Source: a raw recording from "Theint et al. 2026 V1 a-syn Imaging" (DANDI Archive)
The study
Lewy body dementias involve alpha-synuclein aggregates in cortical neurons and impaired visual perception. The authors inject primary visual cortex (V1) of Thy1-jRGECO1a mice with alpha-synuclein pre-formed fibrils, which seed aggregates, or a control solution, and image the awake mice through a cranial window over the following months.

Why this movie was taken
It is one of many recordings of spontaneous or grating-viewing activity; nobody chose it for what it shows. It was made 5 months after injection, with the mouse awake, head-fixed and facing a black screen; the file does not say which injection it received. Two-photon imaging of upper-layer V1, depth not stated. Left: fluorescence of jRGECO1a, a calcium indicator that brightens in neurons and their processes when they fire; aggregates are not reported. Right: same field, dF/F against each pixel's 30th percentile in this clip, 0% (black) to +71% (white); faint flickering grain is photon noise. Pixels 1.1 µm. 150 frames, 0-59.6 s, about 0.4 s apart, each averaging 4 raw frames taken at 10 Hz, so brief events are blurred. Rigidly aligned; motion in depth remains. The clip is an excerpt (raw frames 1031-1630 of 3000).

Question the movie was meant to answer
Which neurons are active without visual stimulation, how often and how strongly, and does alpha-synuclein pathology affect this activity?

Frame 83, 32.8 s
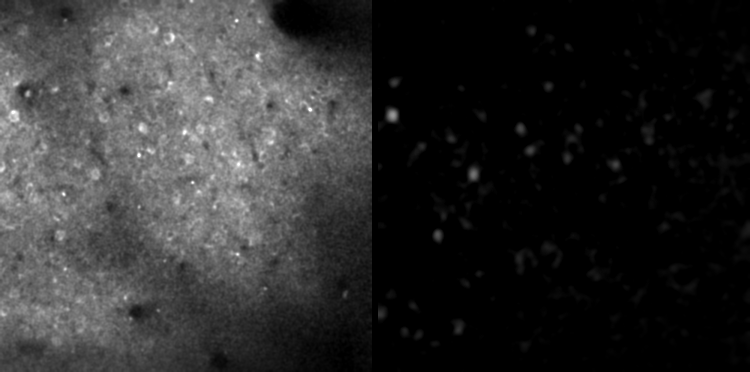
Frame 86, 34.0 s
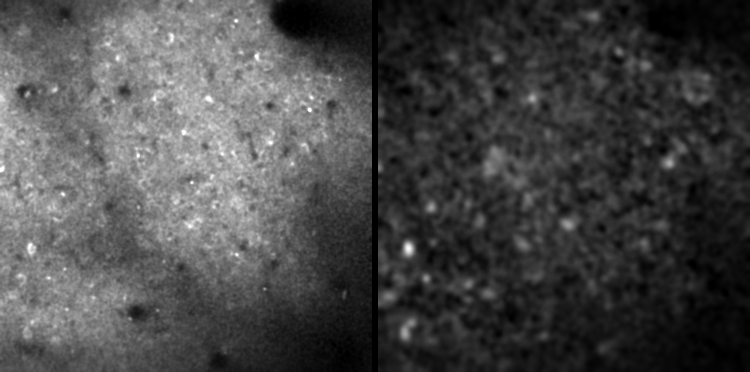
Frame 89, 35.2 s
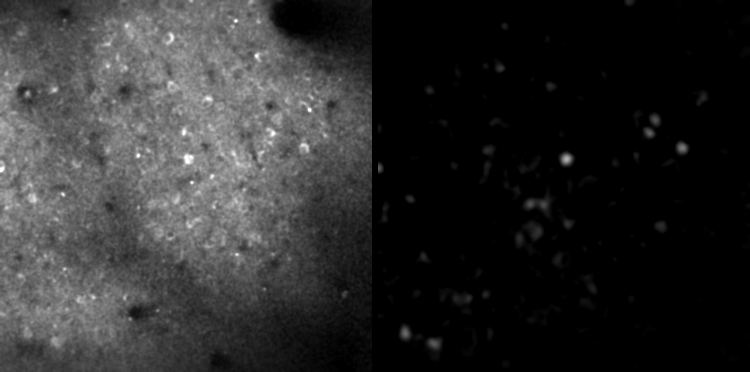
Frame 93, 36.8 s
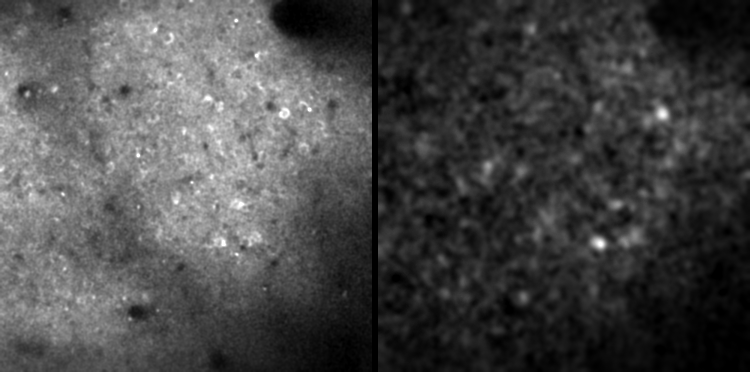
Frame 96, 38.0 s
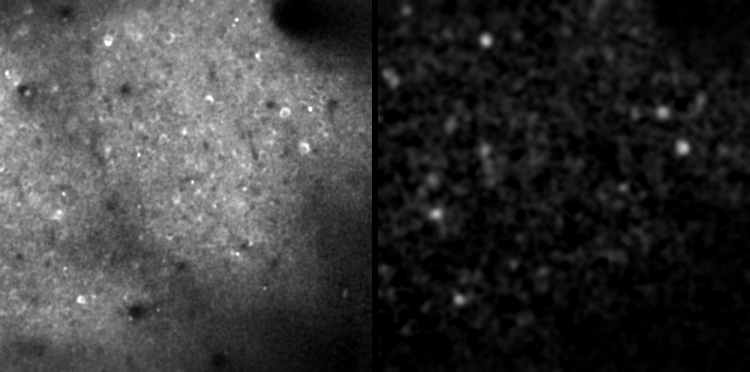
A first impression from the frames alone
One central neuron stands out mainly when the rest of the patch falls silent. Seen: a soma-sized signal at the same place in the fixed close-up is among the few left at 32.8, 35.2 (strong), 35.6, 48.0, 49.2 and 57.6 s, all lull frames, and faintly at 53.2 s as neuropil drops. It is absent at 11.6 and 39.6 s, and inconspicuous in most high-neuropil frames (weak at 1.6 and 32.0 s). The notes treat the lulls separately and do not link this cell across them. Known: cortical neurons differ in coupling to population activity, and weakly coupled 'soloists' exist. Inference: this may be a neuron released or driven during population pauses. There are two duller readings. Its calcium may be constant and only unmasked when neuropil sinks, or each lull may include the same small depth shift bringing this cell into focus, which would weaken the 'real silence' reading.

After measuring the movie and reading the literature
Weakly synchronised neuron; preference for silence unproven
One mouse visual-cortex neuron really is visible in several moments when its neighbourhood goes dark, but most of its activity falls outside those moments, and any extra firing during them is too weak to tell from picking the best of nearly 300 cells in a one-minute clip.

The test this claim most needs, lull-triggered activity over the full 3000-frame recording with a z-stack, cannot be run here. In the one-minute excerpt the claim as worded fails: between 1 of 10 and 6 of 14 of this neuron's event onsets fall in lulls, so most do not, whichever neuropil coefficient or threshold is used.

What is seen is real. At x=188, y=159 a soma fills brightly in the raw panel at frame 89 and appears at the same pixels in frames 83, 90, 121, 124 and 145, all dim frames, and not at equally dark frames 30 and 100. But its largest raw rise is frame 17, outside a lull, and of its nine largest rises only frame 89 is in one. Raw fluorescence is on average lower in lulls than elsewhere.

A weaker form of the idea survives in part. With full neuropil subtraction the cell has the highest lull excess of 292 candidates (single-cell p = 0.014), and at low thresholds 5 of 13 onsets fall in lulls, p = 0.015, for coefficients from 0.7 to 1. At 15% threshold and a coefficient of 0.73 it is 2 of 12, p = 0.49. The cell was picked from 292, and the best cell under shifted lulls does at least as well in 54% of shifts for the excess and 21-72% for low-threshold onsets. That test is conservative: it missed an injected 15% rise in half the lull frames, though it found 20% in all. A modest preference is therefore neither shown nor excluded.

Processing could create much of the impression. The dF/F panel uses a fixed baseline, so cells that ride on neuropil go black in lulls; the lull excess shrinks from +7.6 points with full subtraction to -3.3 with none. Four-frame averaging blurs onsets, and a 60 s excerpt gives only 14 lulls. A small repeatable image change in lulls correlates 0.31 with the cell's trace, so depth shift may add to faint frames, though sharpness barely changes.

Best explanation: a weakly coupled neuron (correlation with field mean 0.23, median 0.66), noticed because its surroundings dim. Mechanism is untested. The statement covers one cell in one clip; other fields do not match, and four other movies show no excess of such cells.

Soloist neurons in V1 and their relation to ON-OFF states are described (PMC13171287, opened). The source paper could not be read. The injection is unknown, so nothing bears on alpha-synuclein.

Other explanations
1. Neuron released or driven by population pauses. For: single-cell tests above; 0.51 corrected rise at frame 89. Against: no rise at lulls 25, 44, 100-102 and 112; most onsets and the largest raw event outside lulls; not significant after choice of cell. The cause is untested: no spikes, cell type or inputs. About 10%.

2. Constant calcium unmasked when neuropil sinks. For: the excess falls from +7.6 points at full subtraction to +4.7 at 0.73, +2.2 at 0.5 and -3.3 at none; raw rises at 83, 90, 121, 145 are only 8-17%. Against: frame 89 is a true raw rise (11% to 49%) and other raw transients are clear. A contributor, not the whole story.

3. A common depth shift at lulls. For: a repeatable fine pattern of lull minus rest survives removal of contrast scaling (r = 0.30, shift null 0.04-0.11), and its strength correlates with the cell's corrected trace (0.31 overall, 0.21 outside lulls). Against: sharpness and similarity barely change (0.083 vs 0.081; 0.813 vs 0.799), static puncta by 3%, and frames 30 and 100 lack the cell. It cannot plausibly give the 38-point raw rise at 89; a contribution to faint frames stays open. About 10%, mainly for faint frames.

4. Rebound just after lulls. Three frames after lulls alone: +1.9 points, p about 0.2-0.25, rank 22-36. Not supported.

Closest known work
Nearest: PMC13171287 (opened): macaque V1/V4 neurons range from soloists to choristers; soloists follow ON-OFF transitions less, though some differ strongly between ON and OFF. Same: a weakly coupled V1 neuron judged against population state. Differs: spikes, macaque, attention task. It cites Okun 2015 for population coupling (not opened). Left as new: only the unproven preference for lulls.

PMC11934222 (opened): a minority of rat frontal pairs become anticorrelated in nonREM, through UP-state timing and not DOWN-state firing. Same: exceptions to synchrony. Differs: sleep, spikes, pairs.

PMC8643497 (opened): fibril-seeded mice, S1 two-photon imaging, increased activity and, during whisking, synchrony. Same: disease model, two-photon calcium. Differs: region, no pause analysis in the passages read.

PMC7224697 (not opened; abstract): population coupling predicts plasticity in a model and Allen data. Same: varied coupling. Differs: no pause preference in the abstract.

PMC5823956 (FISSA, not opened; abstract): neuropil contaminates somatic traces. Same: the measurement problem. Differs: a method.

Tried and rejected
My first version leaned on 1 of 8 onsets in lulls. The sweep of coefficients and thresholds, like an earlier 6 of 20 frames with a sharp rise in lulls, shows that this depends on the detector, so it is no longer used as the main evidence. Also dropped as proof: removing the six frames the reader named (rank 58), which removes the evidence by construction.

Single-cell shift p values are reported but not decisive, because the cell was chosen from 292. Lull cutoffs of 9, 15, 21, 30 frames gave single-cell p 0.08, 0.007, 0.015, 0.02 and max-over-cells p 0.98, 0.63, 0.54, 0.89. The standardised statistic exceeded its null under full subtraction (5.2 against 3.7), through other cells (target rank 15), and not with fitted coefficients (2.25 against 3.73). Three other movies just exceeded it under one lull definition only. Not run: raw 10 Hz frames, a z-stack and the rest of the 3000 frames (not available); grating movie (not opened).

